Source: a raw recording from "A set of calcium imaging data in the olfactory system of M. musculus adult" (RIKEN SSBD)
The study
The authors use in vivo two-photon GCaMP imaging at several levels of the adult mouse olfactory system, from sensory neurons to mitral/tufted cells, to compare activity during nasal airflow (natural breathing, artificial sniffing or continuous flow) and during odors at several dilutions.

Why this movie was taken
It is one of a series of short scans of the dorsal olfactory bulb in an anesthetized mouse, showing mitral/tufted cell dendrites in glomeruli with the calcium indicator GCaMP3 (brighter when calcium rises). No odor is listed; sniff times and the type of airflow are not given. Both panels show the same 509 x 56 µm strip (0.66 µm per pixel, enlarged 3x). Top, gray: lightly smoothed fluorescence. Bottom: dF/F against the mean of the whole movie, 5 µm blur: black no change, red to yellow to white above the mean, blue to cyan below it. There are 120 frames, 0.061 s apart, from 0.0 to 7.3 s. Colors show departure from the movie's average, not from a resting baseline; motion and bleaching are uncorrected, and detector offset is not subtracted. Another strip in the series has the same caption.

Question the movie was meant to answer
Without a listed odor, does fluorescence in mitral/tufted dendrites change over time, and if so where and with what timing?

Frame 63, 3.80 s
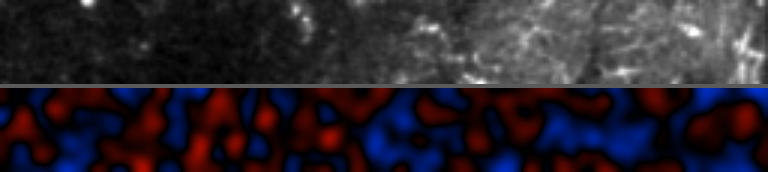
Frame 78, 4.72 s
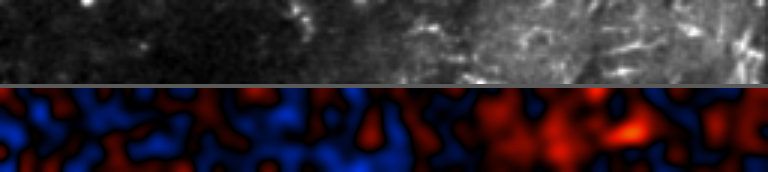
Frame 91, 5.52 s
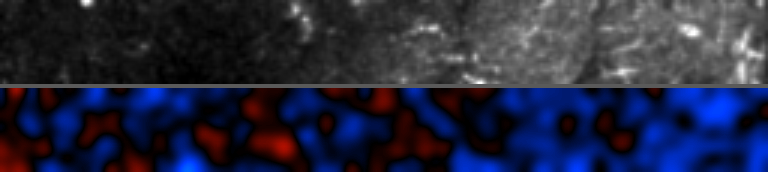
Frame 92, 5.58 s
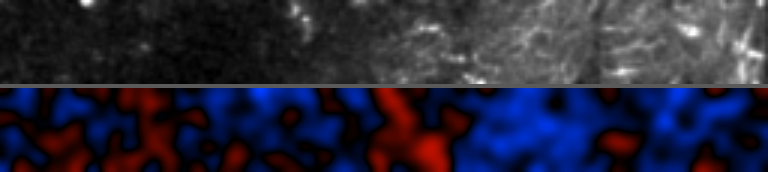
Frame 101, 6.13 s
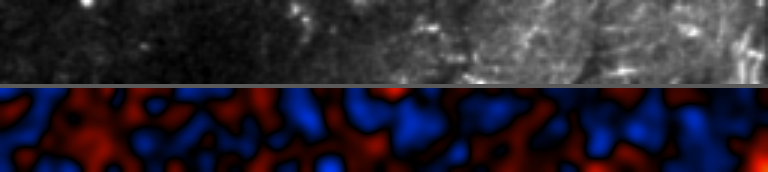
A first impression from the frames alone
One process stays bright for about half a second while most of its glomerulus is quiet. GCaMP3 along a slanting process is strong at 4.72, 4.78, 4.97 and 5.21 s and has lost its distinct excess by 5.40 s, while most surrounding neuropil is near or below average. It stays high through more than one beat of the first tuft, so it is not simply following the beat. Nearby bright processes hold their places. Inference: one mitral, tufted or juxtaglomerular cell fired a long burst apart from its sister cells, or a dendritic segment had a local plateau. Sister cells are often thought to be tightly coupled, so independence within a glomerulus would matter. A local depth change could mimic it.

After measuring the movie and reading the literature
One nerve-cell branch lights up, neighbours stay quiet
In the smell centre of an anesthetized mouse brain, one nerve-cell branch twice brightened by about half for some 0.6 seconds while the tissue around it barely changed, probably because that one cell fired a burst, although the cell itself was not seen.

What cannot be tested comes first. No spikes, breathing trace, static fluorophore or z-stack come with the movie, so the cell, its sister cells and the trigger are not known. Two tests came out weaker than hoped: an upward branch that seemed to join the event is not significant once local neuropil is removed, and the apparent repeat in movie 41 does not stand out in a blind count.

Mitral and tufted cells that share a glomerulus share sensory input and are coupled there, so a process that lights up alone is worth checking. The observation itself holds. At frames 78-87 a slanting process brightens by up to 57% for 0.61 s. Over frames 78-86 near neuropil changes by +2.6%, the remaining glomerulus by -0.1% and two bright neighbours by about 1% either way. With neuropil regressed out +44% is left, 12.9 times the spread outside events. Of 9 bright structures in this part of the strip, only this one passes a local excess of 0.10.

The artefacts checked do not explain it. Mean offsets are a tenth of a pixel, a 3-pixel shift would lower the signal by less than 9%, no pixel saturates, and width and place stay fixed while the peak nearly triples. The colour panel compares with the whole-movie mean and blurs by 5 um, and the excerpt cuts a narrow strip; the event is also in the gray panel against a local baseline, so these did not make it, but the strip does hide the rest of the cell.

It also happened before: at frames 45-54 the same footprint rose by up to 42%, with a map correlation of 0.87. So the count is 2 events in 1 process. One other structure, across the dark gap, was also up in event 2, and the glomerulus rose by 2-4% near both events, so 'alone' means nearly alone.

The best explanation is a burst in one labelled cell, its calcium decaying slowly in GCaMP3 (inference, about 65%). A local dendritic event is the main rival (15%), kept open by the weak branch. Independence of sister cells is not shown: neuropil is a mixed signal, and the process may belong to another glomerulus.

The likely source, Iwata and colleagues 2017, could not be read. The nearest paper opened reports diverse timing among sister tufted cells in averaged inhalation responses. What is left is a single-process, unaveraged, no-odor example, n = 1. It is a clear case of a known kind, worth a z-stack and a breathing trace.

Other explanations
1. Local dendritic plateau or branch spike, about 15%. For: strong only in the shaft; branch weak; event 2 flat-topped. Against: event 1 is not flat-topped; the shaft is followed over roughly 45 um; GCaMP3 smooths bursts into such shapes. Cannot be decided from a 56 um strip.
2. Non-M/T cell, such as a plateau-spiking glomerular interneuron with leaky expression, about 8%. For: such cells exist. Against: the record labels M/T dendrites.
3. Breath-locked response of a cell with its own phase, about 7% as the sole cause. For: the two peaks are 32 frames (1.96 s) apart, with a small rise in the glomerulus each time. Against: no third event near frame 113. Sniff times are missing, so it cannot be tested.
4. Depth movement or lateral motion, about 3%. For: no static fluorophore, no z-stack. Against: neighbours flat, offsets <= 0.1 px, no width or centre change, same footprint twice.
5. Noise, colour scale, averaging against the whole-movie mean, or bleed-through, <2%. Against: present in the raw gray panel with a local baseline, 12.9 SD, unsaturated.

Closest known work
Nearest: PMC6597857 (opened). Same: two-photon imaging of tufted and mitral cells in vivo; sister superficial tufted cells of one glomerulus differ in inhalation-linked latency and duration. Differs: GCaMP6f, somata, averages over artificial inhalations, mostly odor-evoked. Left as new: two unaveraged, no-odor events in one process with flat surroundings, n = 1 process.
PMC5890244 (opened): sister M/T cells of the M72 glomerulus respond diversely to odors in awake mice; spikes, odor driven.
PMC6096045 (opened): bursting external tufted and plateau-spiking microglomerular cells in slices; possible mechanisms, no dendritic calcium in vivo.
PMC3578271 (opened): about 90% of odor-responsive juxtaglomerular neurons fire without odor, while glomerular neuropil shows no spontaneous calcium transients except with deep breaths. Differs: bolus dye, mixed cells; the deep-breath exception is a caution here.
PMC7378796 (opened): sniff-locking of OSN and M/T calcium signals, down to single cells; averages.
PMC13116878 (opened): resting activity levels similar within a glomerulus in awake mice; slow ratio map, points the other way on a slow time scale.

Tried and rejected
Motion by registration in three regions and simulated shifts: too small; a first registration script failed. Width or centre change: none that tracks the signal. Bleaching: wrong shape and sign. Saturation: only in the blob and not in the process. A regular 1.9 s rhythm: no third event; the bump at frames 19-25 is glomerulus-wide (+3% after regression). Propagation: half-rise spread of 1.5 frames is at the noise limit. A co-active fork: narrowed, as the upward branch fails the ring-corrected test. The spot at x 594, y 5 as part of the same cell: rises earlier (frame 74.7), correlates 0.20 outside the event, not clear in event 1, so left open. Movie 41 as a firm repeat: withdrawn to tentative after the blind count. The slowly varying curved process in movie 41 was not counted. Matching to full fields: no reliable match.

